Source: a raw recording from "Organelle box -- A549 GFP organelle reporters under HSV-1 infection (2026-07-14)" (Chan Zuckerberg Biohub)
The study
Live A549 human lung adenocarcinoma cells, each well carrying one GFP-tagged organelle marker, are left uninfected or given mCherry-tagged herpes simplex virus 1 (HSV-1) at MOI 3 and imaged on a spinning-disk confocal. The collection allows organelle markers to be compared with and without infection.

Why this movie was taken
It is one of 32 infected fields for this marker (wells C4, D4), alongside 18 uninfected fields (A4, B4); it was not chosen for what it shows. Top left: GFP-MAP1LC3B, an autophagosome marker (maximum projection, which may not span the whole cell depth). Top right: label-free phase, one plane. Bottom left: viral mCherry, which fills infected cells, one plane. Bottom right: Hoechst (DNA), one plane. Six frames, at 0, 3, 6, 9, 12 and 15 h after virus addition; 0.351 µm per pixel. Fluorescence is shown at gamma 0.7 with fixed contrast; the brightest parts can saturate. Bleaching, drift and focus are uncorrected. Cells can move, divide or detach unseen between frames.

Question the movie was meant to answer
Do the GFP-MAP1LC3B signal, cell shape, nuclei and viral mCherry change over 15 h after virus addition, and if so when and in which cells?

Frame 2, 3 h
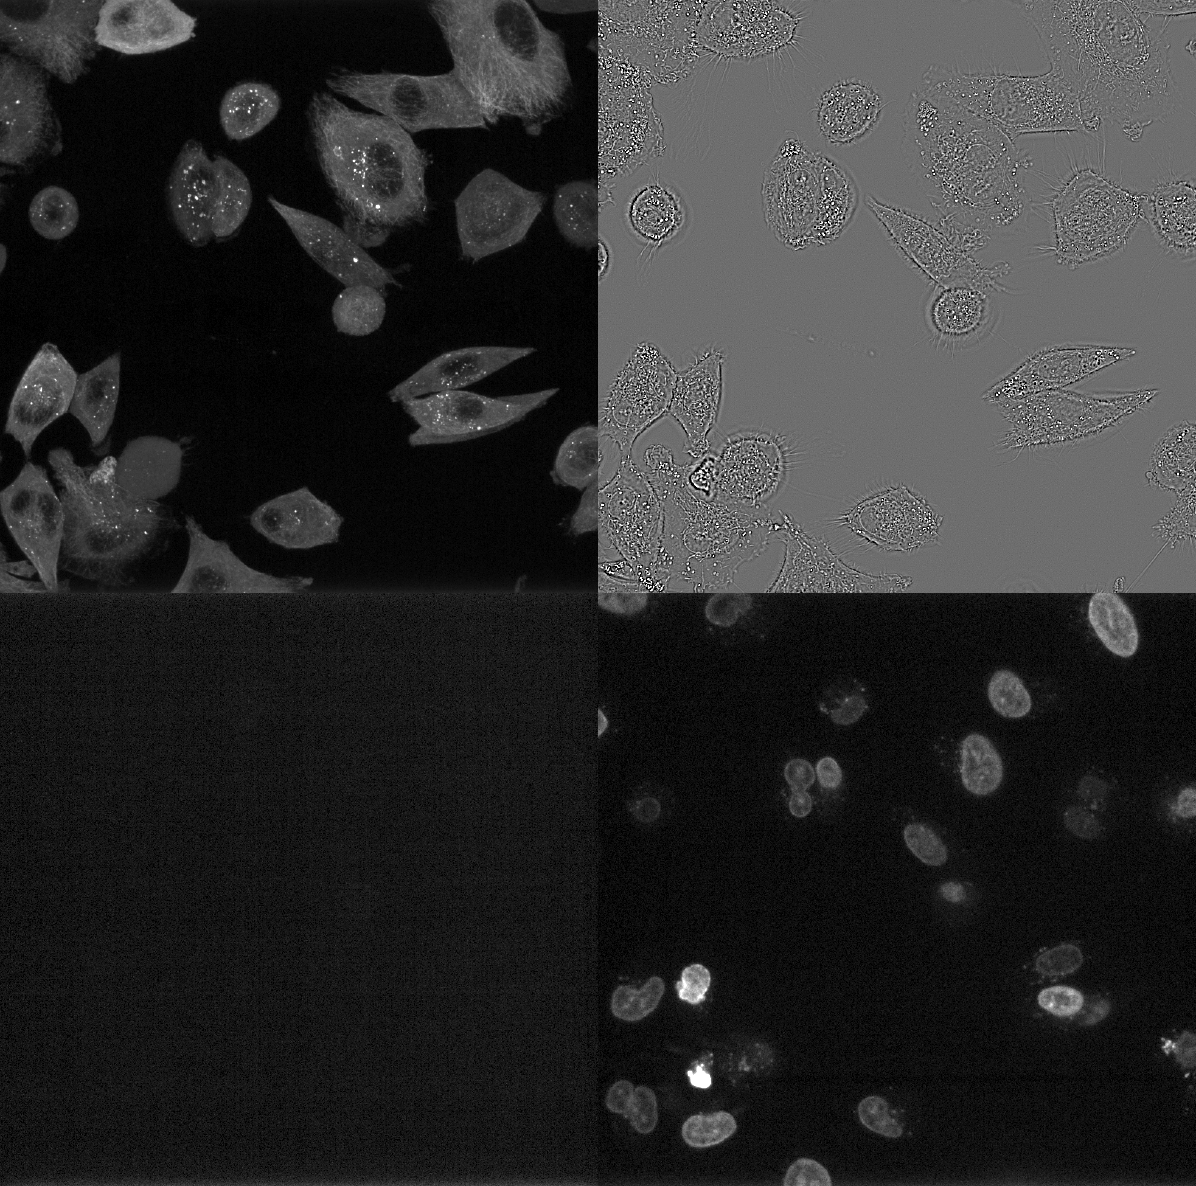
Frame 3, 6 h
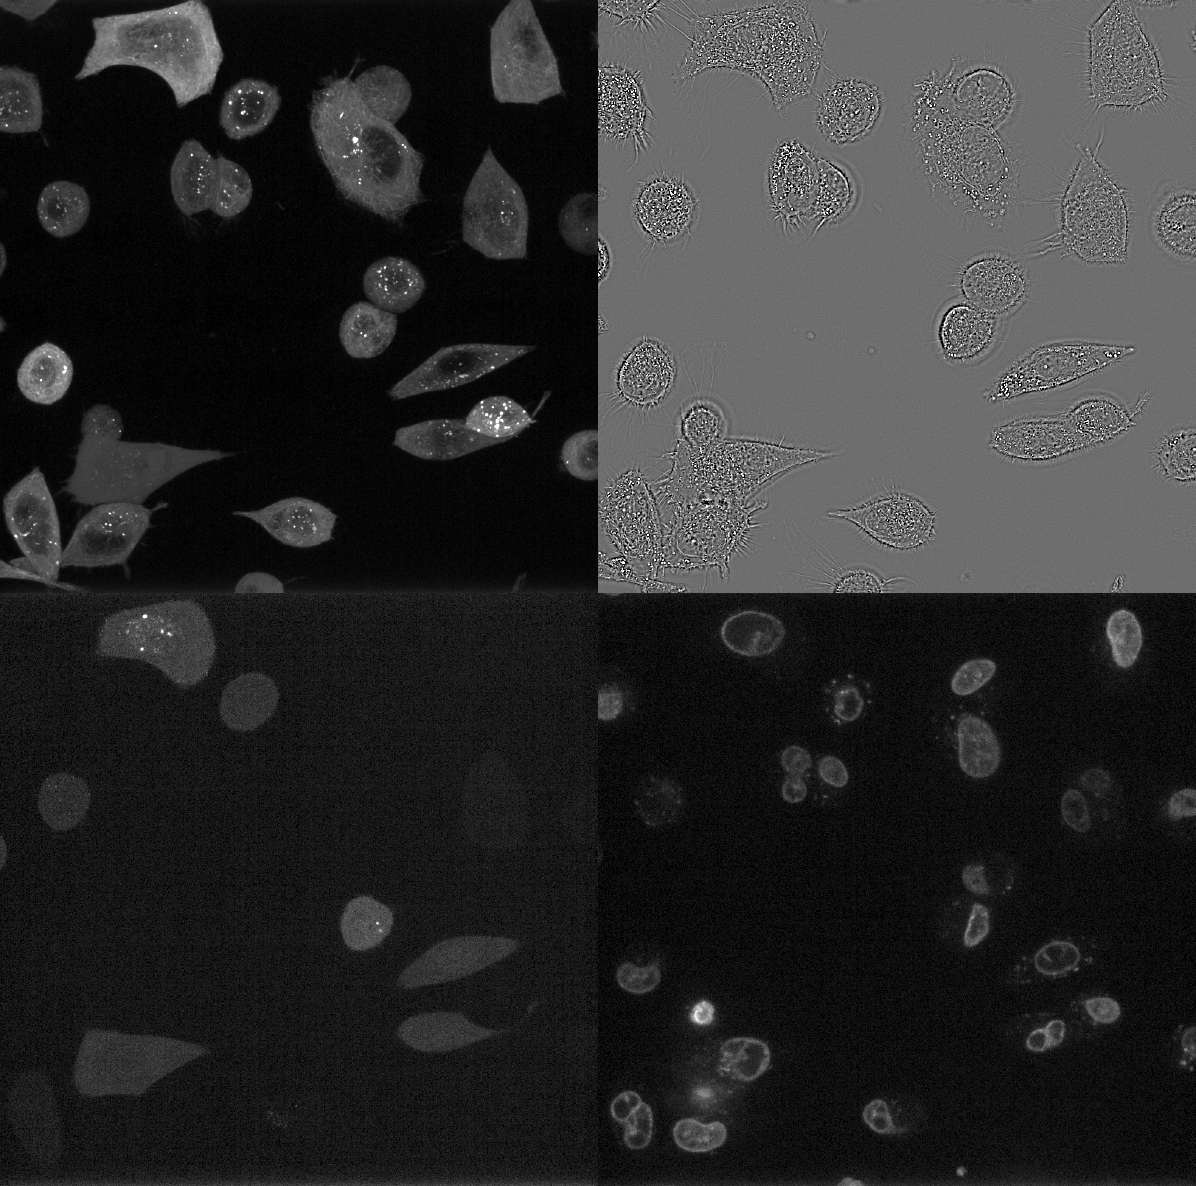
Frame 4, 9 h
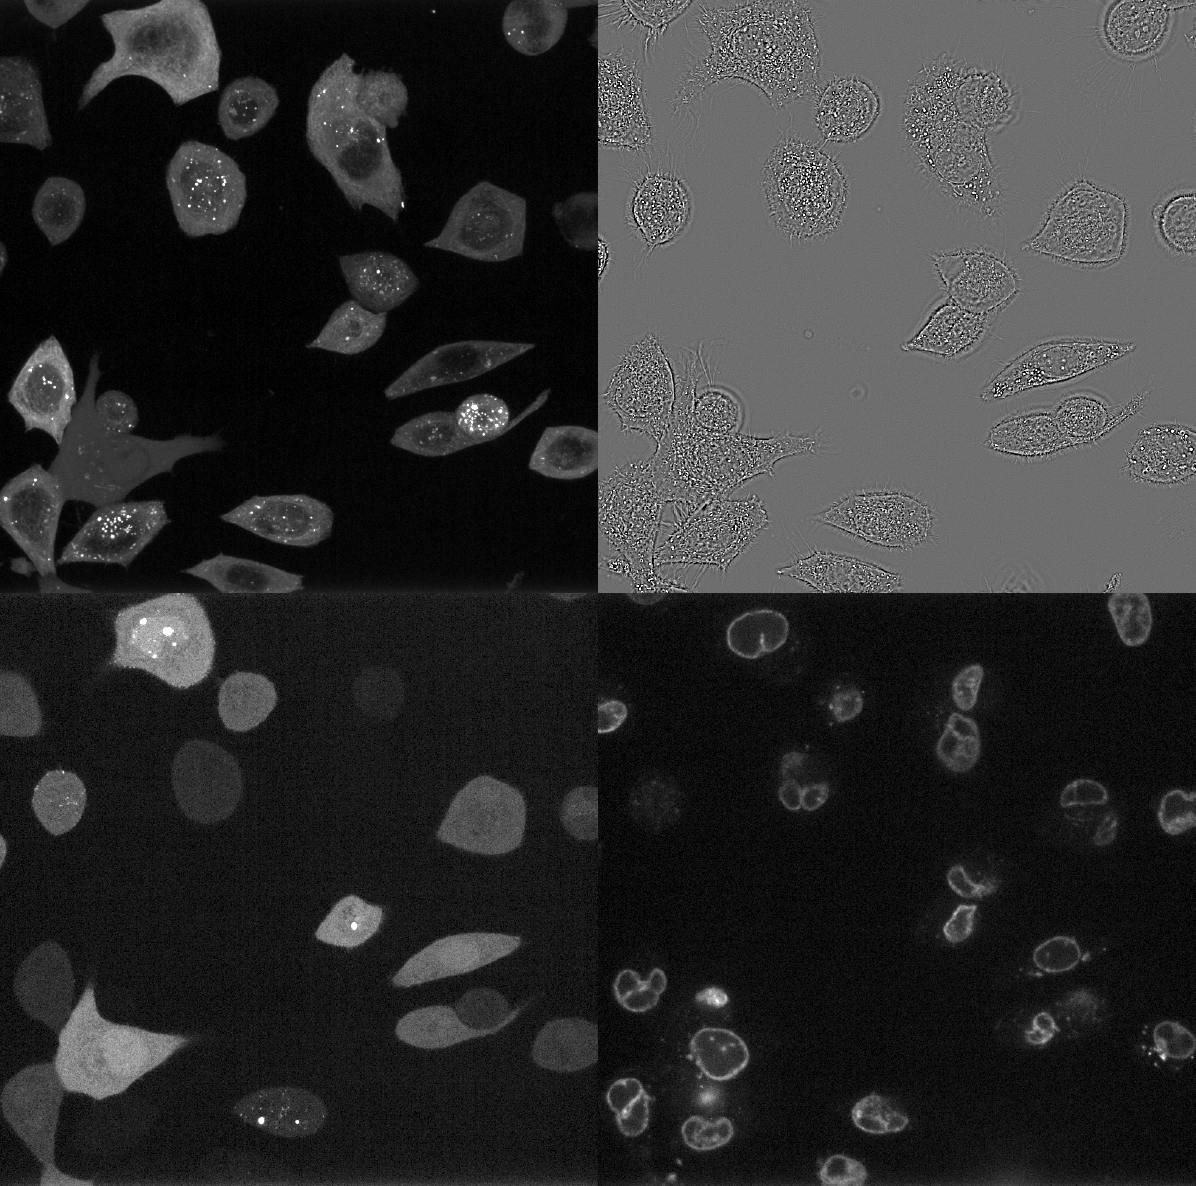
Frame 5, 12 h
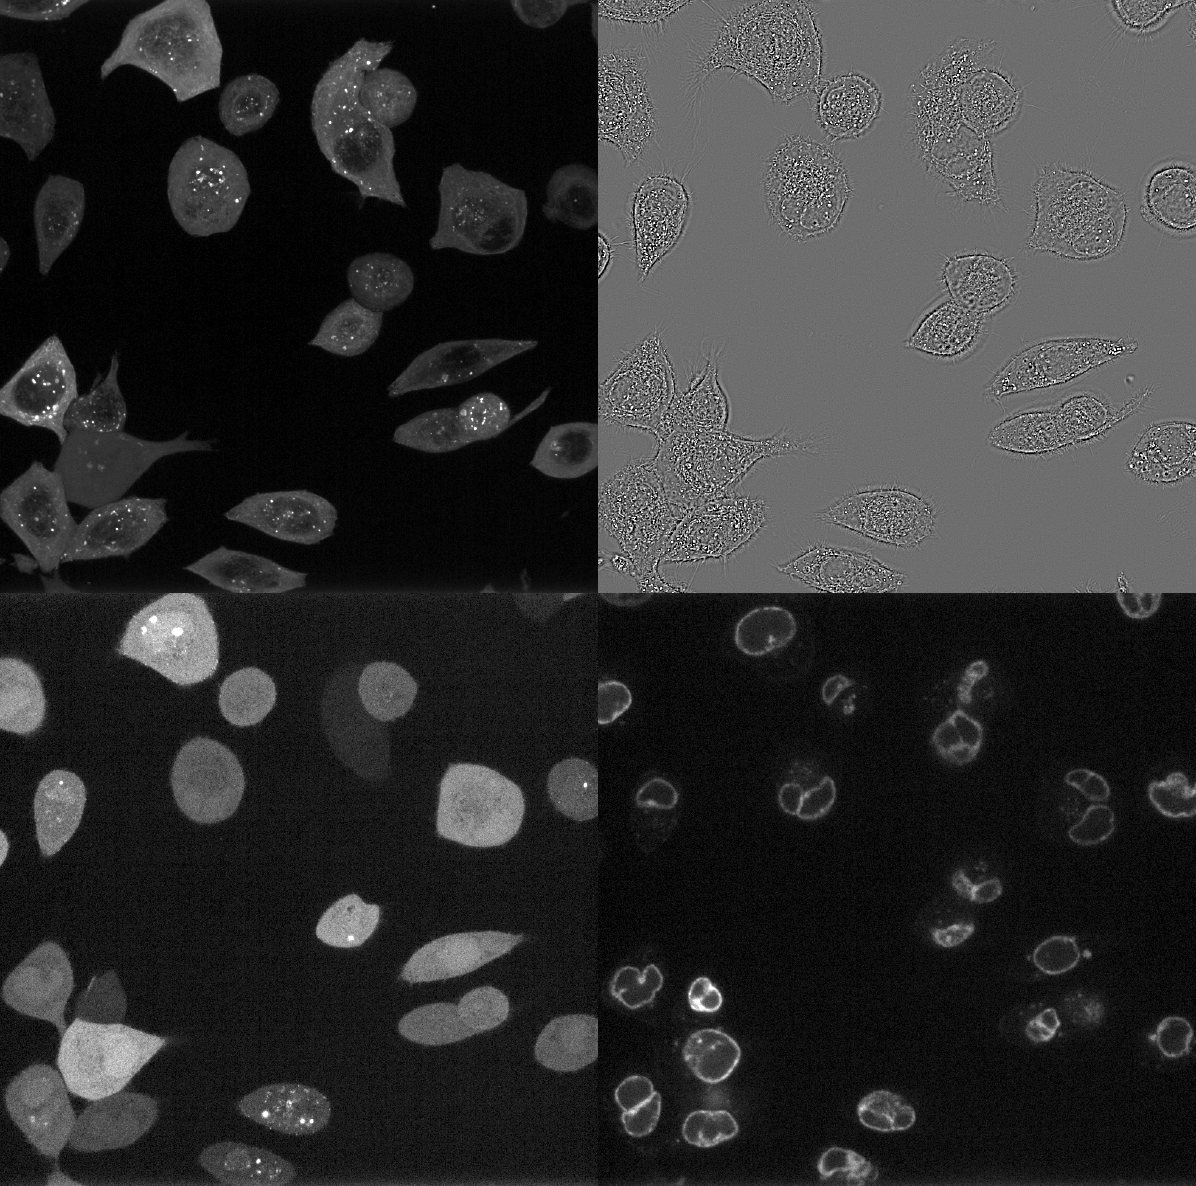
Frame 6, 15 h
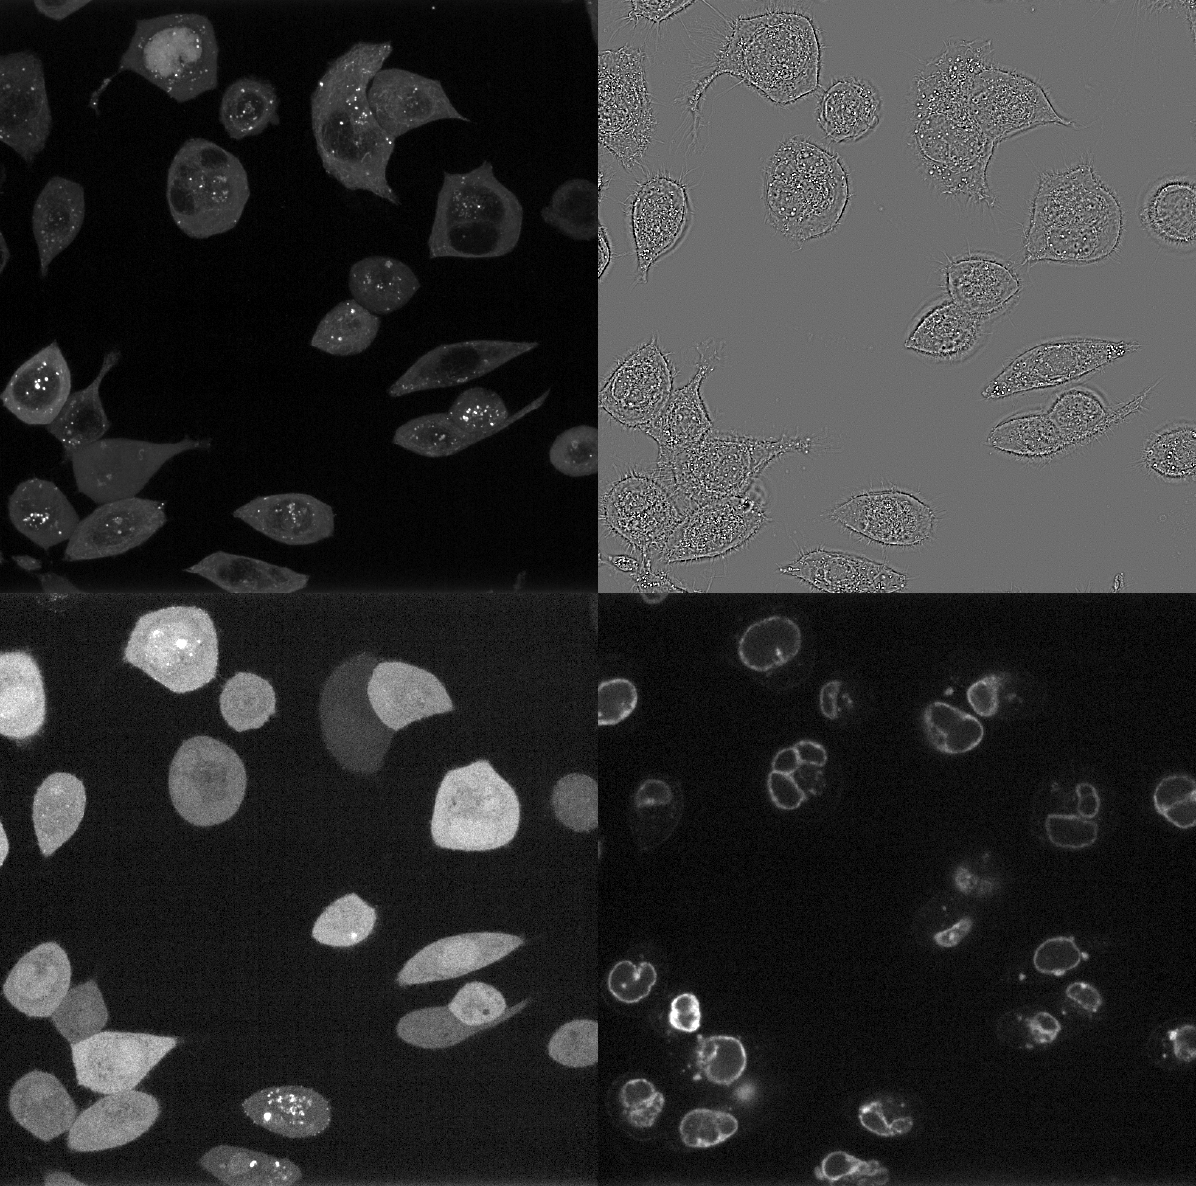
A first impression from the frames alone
LC3 becomes concentrated over the cleared nucleus as cytoplasmic LC3 falls. Seen: at 12 h GFP-LC3 fills the cytoplasm of this cell. At 15 h the brightest LC3 lies over the Hoechst-rimmed nucleus, the surrounding cytoplasm is much dimmer, and small cytoplasmic puncta remain. mCherry stays bright, so gross rupture is unlikely. Known: GFP-LC3 can be held in the nucleus and exchange slowly with the cytoplasm. Inference: nuclear retention during cytoplasmic loss, import, or altered envelope permeability. Cytoplasm overlying the nucleus in the maximum projection is an alternative. It is one cell at the last time point.

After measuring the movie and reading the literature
LC3 switches from cytoplasm to nucleus late
Late in herpes simplex infection, 2 of 81 measured infected nuclei (plus one less certain) belonged to flat cells in which the autophagy protein LC3 faded from the cytoplasm while the nucleus, dark before, became about two to three times brighter.

First, what is missing: no z-stack, free-GFP, lipidation-mutant or envelope test could be run, so the mechanism is open, and virus causation is not shown.

LC3 marks autophagosomes, but much of it is soluble. In uninfected A549 cells here nuclei are darker than cytoplasm: median nucleus-to-ring ratios are 0.30-0.52 and none of 462 pooled measurements exceeds 1.13.

The first reader's cell is real. At 12 h it is flat, mCherry-bright, with a Hoechst-rimmed nucleus that is dark in GFP. At 15 h the nucleus is brightest, with an edge that follows the rim and its notch; the cytoplasm is dim apart from puncta. Nuclear GFP rises 155 to 293, the ring falls 270 to 87. Eleven other linked nuclei in the field lost GFP over the same interval.

It is not alone. A flat spindle cell in well C4 does the same over 12, 15 and 18 h: nucleus 36, 89, 106; ring 84, 47, 26. A rounded cell in C_4_4 looks similar but is doubtful. D_4_1 showed none. The count is 2 clear cells, 3 at most, of 81 measured infected nuclei.

Could processing have made it? A maximum projection can stack cytoplasm over a nucleus, and rounded infected cells do produce false high ratios: 6 of 8 automatic switch hits were not these cells, and 4 of 8 came before 12 h. In the two flat cells the matching edge, the notch and the dark nuclei at 12 h argue against this, but only the stacks can settle it. Gamma was inverted, neighbours do not change alike, and bleaching cannot brighten a nucleus.

Of the reader's readings, simple retention is disfavoured because integrated nuclear GFP rises 1.6- and 1.9-fold while whole-cell GFP falls 44% and 32%. Gross rupture or an open envelope is disfavoured because mCherry remains and its ratio barely moves. Entry and holding of soluble LC3 with loss of the cytoplasmic pool fits best, as inference. A dying-cell programme or cleavage of GFP from LC3 may underlie it. GFP ratio showed no relation to mCherry level.

Nuclear GFP-LC3 is known in resting cells (PMC2843706) and after stretch or export block (PMC13622259). The nearest HSV-1 paper saw no nuclear GFP-LC3 at 6 h (PMC12294389). What remains new is the late reversal in single live cells. The record has no paper.

Next: the archive's own GFP stacks for all 32 infected fields, then free GFP and lipidation-defective LC3.

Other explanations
1. Pure nuclear retention while the cytoplasm drains (about 0.15). For: cell GFP falls 44% and 32%. Against: nuclear GFP rises 1.9- and 2.9-fold, unless height or z-range changes alter the projected value.
2. Cytoplasm over the nucleus, or rounding (about 0.05 for the flat cells; stronger for the round C_4_4 cell). For: rounding gives false high ratios in many infected cells. Against: sharp edge and notch match the Hoechst rim; the cells stay flat; the same nuclei are dark at 12 h.
3. mCherry bleed-through (about 0.02). Against: mCherry is already bright at 12 h when the nucleus is dark in GFP.
4. A late cell-death programme with altered pores (overlaps with the best explanation and could be its cause; not testable here). For: cytoplasmic loss. Against gross rupture: mCherry stays high, outline and puncta persist.
5. GFP cut from LC3: not excluded. Free GFP alone should distribute more like mCherry, and was equal between compartments in PMC2843706.
6. Open breach of the envelope (about 0.03). A breach should even out GFP rather than give a 3-4-fold step.

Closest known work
PMC12294389 (opened), the nearest: HSV-1 and GFP-LC3 in HOG cells, MOI 40, fixed at 6 h; no nuclear GFP-LC3; nuclear antibody signal judged non-specific. Same: virus, marker, question; nuclei are dark at comparable times here. Different and left as new: a live switch at 12-18 h in 2 cells.
PMC2843706 (opened passages): EGFP-LC3 enriched about 1.8-fold in resting COS-7 nuclei, also for a lipidation-defective mutant; no infection, no switch.
PMC13622259 (opened passages): nuclear LC3 rises with leptomycin B or stretch; same kind of event, no virus.
PMC6584977 (opened passages): HSV-1 dilates nuclear pores at 16 h with Us3; LC3 not mentioned in the passages read.
PMC3416809 (opened passages): GFP-LC3 puncta in HSV-1-infected mouse L and gro29 cells.
PMC3976295, PMC6203436 (not opened, abstracts): other proteins (PABPC, RNA-binding proteins) move to the nucleus when mRNA is destroyed.

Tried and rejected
Automatic ratio screen: most ratios above 1.3 in infected wells come from rounded, overlapping or badly masked cells; they occur from 0-3 h on. Not used as a frequency.
Linked-nucleus screen (ratio below 0.9 to above 1.3, core up 1.3-fold, ring down to 0.7 or less, 3 h apart): 8 of 342 pairs in infected wells, 0 of 252 in uninfected. For pairs ending at 12 h or later, 4 of 168 against 0 of 135. Only 2 of the 8 are the flat cells. The uninfected zero is partly because those cells seldom round, so it does not isolate the switch.
Viral load: Spearman of ratio with nuclear mCherry 0.04, 0.02, 0.11, 0.006: no link found; weak because ratios are contaminated.
A bright rounded C_4_10 cell (192,411; ratio 9.5) has fragmented Hoechst and almost no mCherry: rejected. C_4_10 209,279 and C_4_4 34,420 meet the screen but are round: not counted. C_4_10 neighbour 367,374 also rose 1.53-fold at 12-15 h through 0.77-fold ring; below the criteria.
Searches found no report of this switch; they cover open titles and abstracts only.

